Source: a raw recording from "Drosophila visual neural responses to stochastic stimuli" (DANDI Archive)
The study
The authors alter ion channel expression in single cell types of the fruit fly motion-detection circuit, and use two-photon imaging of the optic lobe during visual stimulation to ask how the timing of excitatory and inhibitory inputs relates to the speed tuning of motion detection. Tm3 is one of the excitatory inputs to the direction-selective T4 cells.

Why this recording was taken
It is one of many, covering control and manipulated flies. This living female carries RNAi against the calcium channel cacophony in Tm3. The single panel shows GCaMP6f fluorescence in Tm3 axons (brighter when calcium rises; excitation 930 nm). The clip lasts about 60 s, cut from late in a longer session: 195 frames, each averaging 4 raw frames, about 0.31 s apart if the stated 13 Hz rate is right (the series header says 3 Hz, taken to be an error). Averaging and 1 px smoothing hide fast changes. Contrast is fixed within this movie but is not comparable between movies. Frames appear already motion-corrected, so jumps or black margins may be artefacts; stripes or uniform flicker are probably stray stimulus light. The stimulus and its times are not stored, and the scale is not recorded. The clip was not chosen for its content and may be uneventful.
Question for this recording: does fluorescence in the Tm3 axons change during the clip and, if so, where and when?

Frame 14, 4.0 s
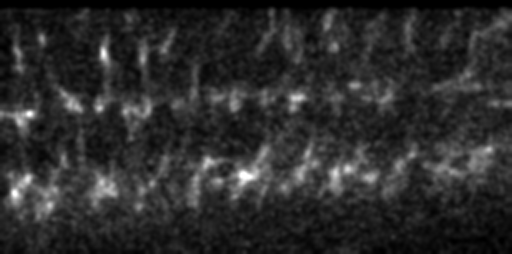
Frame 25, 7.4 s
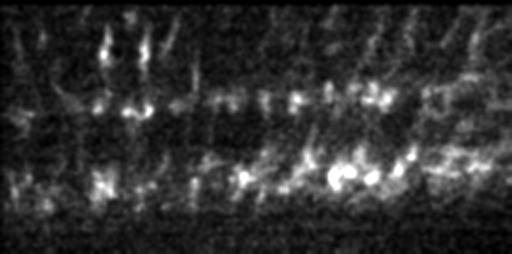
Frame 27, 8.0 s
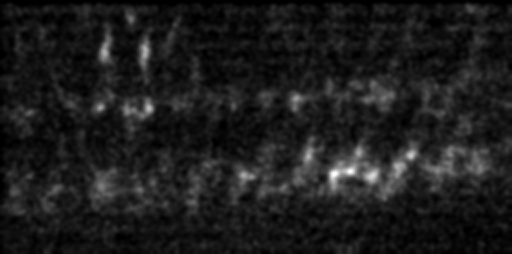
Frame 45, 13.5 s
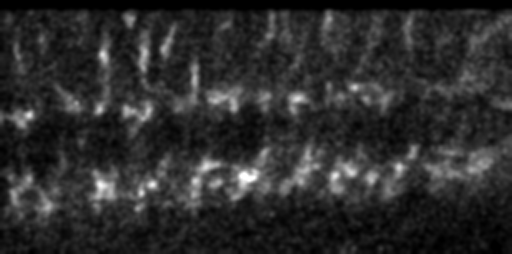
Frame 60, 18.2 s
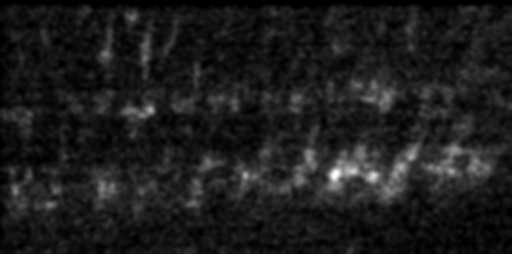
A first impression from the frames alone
One group of Tm3 columns peaks about 5 s after each shared onset, as activity elsewhere ends: a possible stimulus-offset or return-to-grey response. Seen: the group peaks at 7.4, 17.5, 27.7, 37.2-38.2, 47.4 and 57.5 s. Each peak comes about 4.6-5.5 s after the shared rise begins (about 2.2, 12.3, 22.2, 32.6, 42.2 and 52.3 s). At 47.1 s the group is near rest while other columns are active; at 47.4 s it clips while the outermost terminals barely change. Established: Tm3 responds to light increments, so a column held dark during a stimulus should respond when the screen returns to mean grey. Inference: each cycle could be about 5 s of stimulus and about 5 s of blank, with this group excited by the transition rather than by the stimulus. A bright feature reaching its receptive field late in each stimulus is the main alternative. The order recurs in six cycles, but which columns were dark is unknown.

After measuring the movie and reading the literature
Quiet fly visual columns flare near stimulus end
In one of six flies, motion-pathway axons over about the right half of the image brightened sharply in all six 10-second cycles, at about the time the flickering stimulus appeared to stop, but whether the stop itself or a late bright flash caused this is unresolved.

The test that would decide the cause, alignment to the stimulus record, cannot be run, and the substitute does not favour the reader's reading. The observation holds; its cause is open.

What is seen. Tm3 cells carry ON (brightening) signals to T4 motion detectors. In this cac-RNAi fly, terminals at x~322-405 step up at frames 25, 57, 90, 122, 155 and 187: six of six cycles, mean interval 9.97 s, jitter at most one frame. The signal rises 1.7-4.6-fold, while the outermost left terminals fall in five of six. Registration shifts are small, the pattern is stable and clipping is minor. The region is wider than described: five of twelve equal bins over the row rise in every cycle. At the event other columns are also at 1.2-3.5 times grey level, so the group is conspicuous partly because it started low. It was, however, active during stimulation in cycles 1-2, and half the bins also rise near onset in every cycle.

What it is locked to. Stray light in tissue-poor pixels fluctuates for about 5 s and is quiet for about 5 s, supporting the guess of 5 s stimulus and 5 s blank. The fluctuation does not repeat, yet the event does, so it is tied to a fixed point in the protocol. That point is near stimulus end, but the rise comes at phase 7.1-7.4 s and flicker falls at about 7.7-8.0 s, so the rise may come first. Stray light in the frame before the jump may be raised; this depends on how fluorescence leak is removed. Averaging four raw frames blurs just this interval.

Other flies. None of five other movies shows an end event by the same criterion, which does detect onset rises in four of them; one control gives no detection at all. Two of the five share this genotype, so RNAi alone does not explain it. Screen position might, by inference.

Interpretation. Return to grey is the leading account at about 50%; a late bright step about 30%. Release from surround inhibition could be the mechanism, but below-grey activity is small and limited to cycles 4-6.

Print. The source paper could not be opened. Nearest opened is PMC13211874: ON-pathway calcium responses to flashes, returning to baseline at light offset. PMC8891015 shows Tm3 is ON-type under white noise. Neither describes this event in the passages read. What is left as new is small: one fly, six cycles, unknown cause.

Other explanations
1. A bright step in the last 0.3-1 s of each stimulus, local or full-field (about 30%). For: apparent rise before the fall in flicker; possible stray-light excess in the preceding frame (also). Against: excess at the event itself changes sign with the leak reference (about -9 or +3); screen-average sequences do not repeat, so such a step would have to be a fixed part of the protocol; local luminance is unmeasured.
2. Release from surround inhibition in columns looking at or beyond the screen edge: a mechanism that overlaps with return to grey, not a separate share (about 15-20% as the dominant mechanism). For: group at or slightly below grey in cycles 4-6. Against: above grey in cycles 1-2; suppression (0.86-0.92) is small against a single-frame sd of 0.21 and mixed with dimming; no receptive fields.
3. Motion, focus or gain (about 5%). Against: left terminals fall in 5/6 cycles while the group rises; stable pattern. z-motion not directly measured, and stimulus-locked movement is possible.
4. Spontaneous or behaviour-linked activity (about 5%). Against: 9.97 s interval with one-frame jitter.
5. cac RNAi effect (about 5%). Against: 2 of 2 other cac-RNAi flies lack it; one fly cannot settle it.

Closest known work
Nearest opened: PMC13211874 (opened, passages only). GCaMP6f in Mi1, C2 and C3 under full-field flashes: ON transient then plateau, return to baseline at light offset; Mi1 has a fast ON and slow OFF subfield. Same: columnar ON-pathway calcium responses to luminance steps. Differs: other cell types, no flicker-to-grey transition in the passages read. Left as new: only a recurrent event near flicker end in Tm3 terminals of one fly, cause unknown.
PMC8891015 (opened, passages only): Tm3 voltage is positively correlated with luminance under binary white noise; cells with receptive fields near the bezel were excluded so the surround was covered. Same: Tm3 is ON-type. Differs: voltage, no end response in the passages read.
PMC8371135 (opened, passages only): centre-surround fields of T5 inputs; relevant to the surround rival, but OFF pathway.
PMC7485980 (opened): no match for Tm3.
PMC5435463 (not opened): T4-input connectome.

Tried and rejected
- Frozen repeated stimulus: screen-average stray light does not repeat; a local repeated feature is not excluded.
- In-plane motion as cause: small shifts, stable pattern.
- Uniform gain or stray light: left terminals fall in 5/6 cycles.
- Clipping: at most 0.42% of pixels; it can only lower peaks.
- Averaging four raw frames, 1 px smoothing and the fixed contrast: cannot create a regional threefold rise, but they blur the timing by about 0.3 s, which is exactly what decides before versus after stimulus end. The 60 s excerpt gives only six cycles and says nothing about the rest of the session.
- Linear stray-light model: predicts at most 1.25x at the event, but cross-validated r is -0.1, so it cannot exclude luminance drive.
- Automatic fit of stimulus end: unreliable, swapped on and off phases in some movies.
- Leak-corrected stray light as a brightness record: sign depends on the leak reference, so it neither supports nor excludes a late bright step.
- A unique 'group': most of the row is raised at the event.

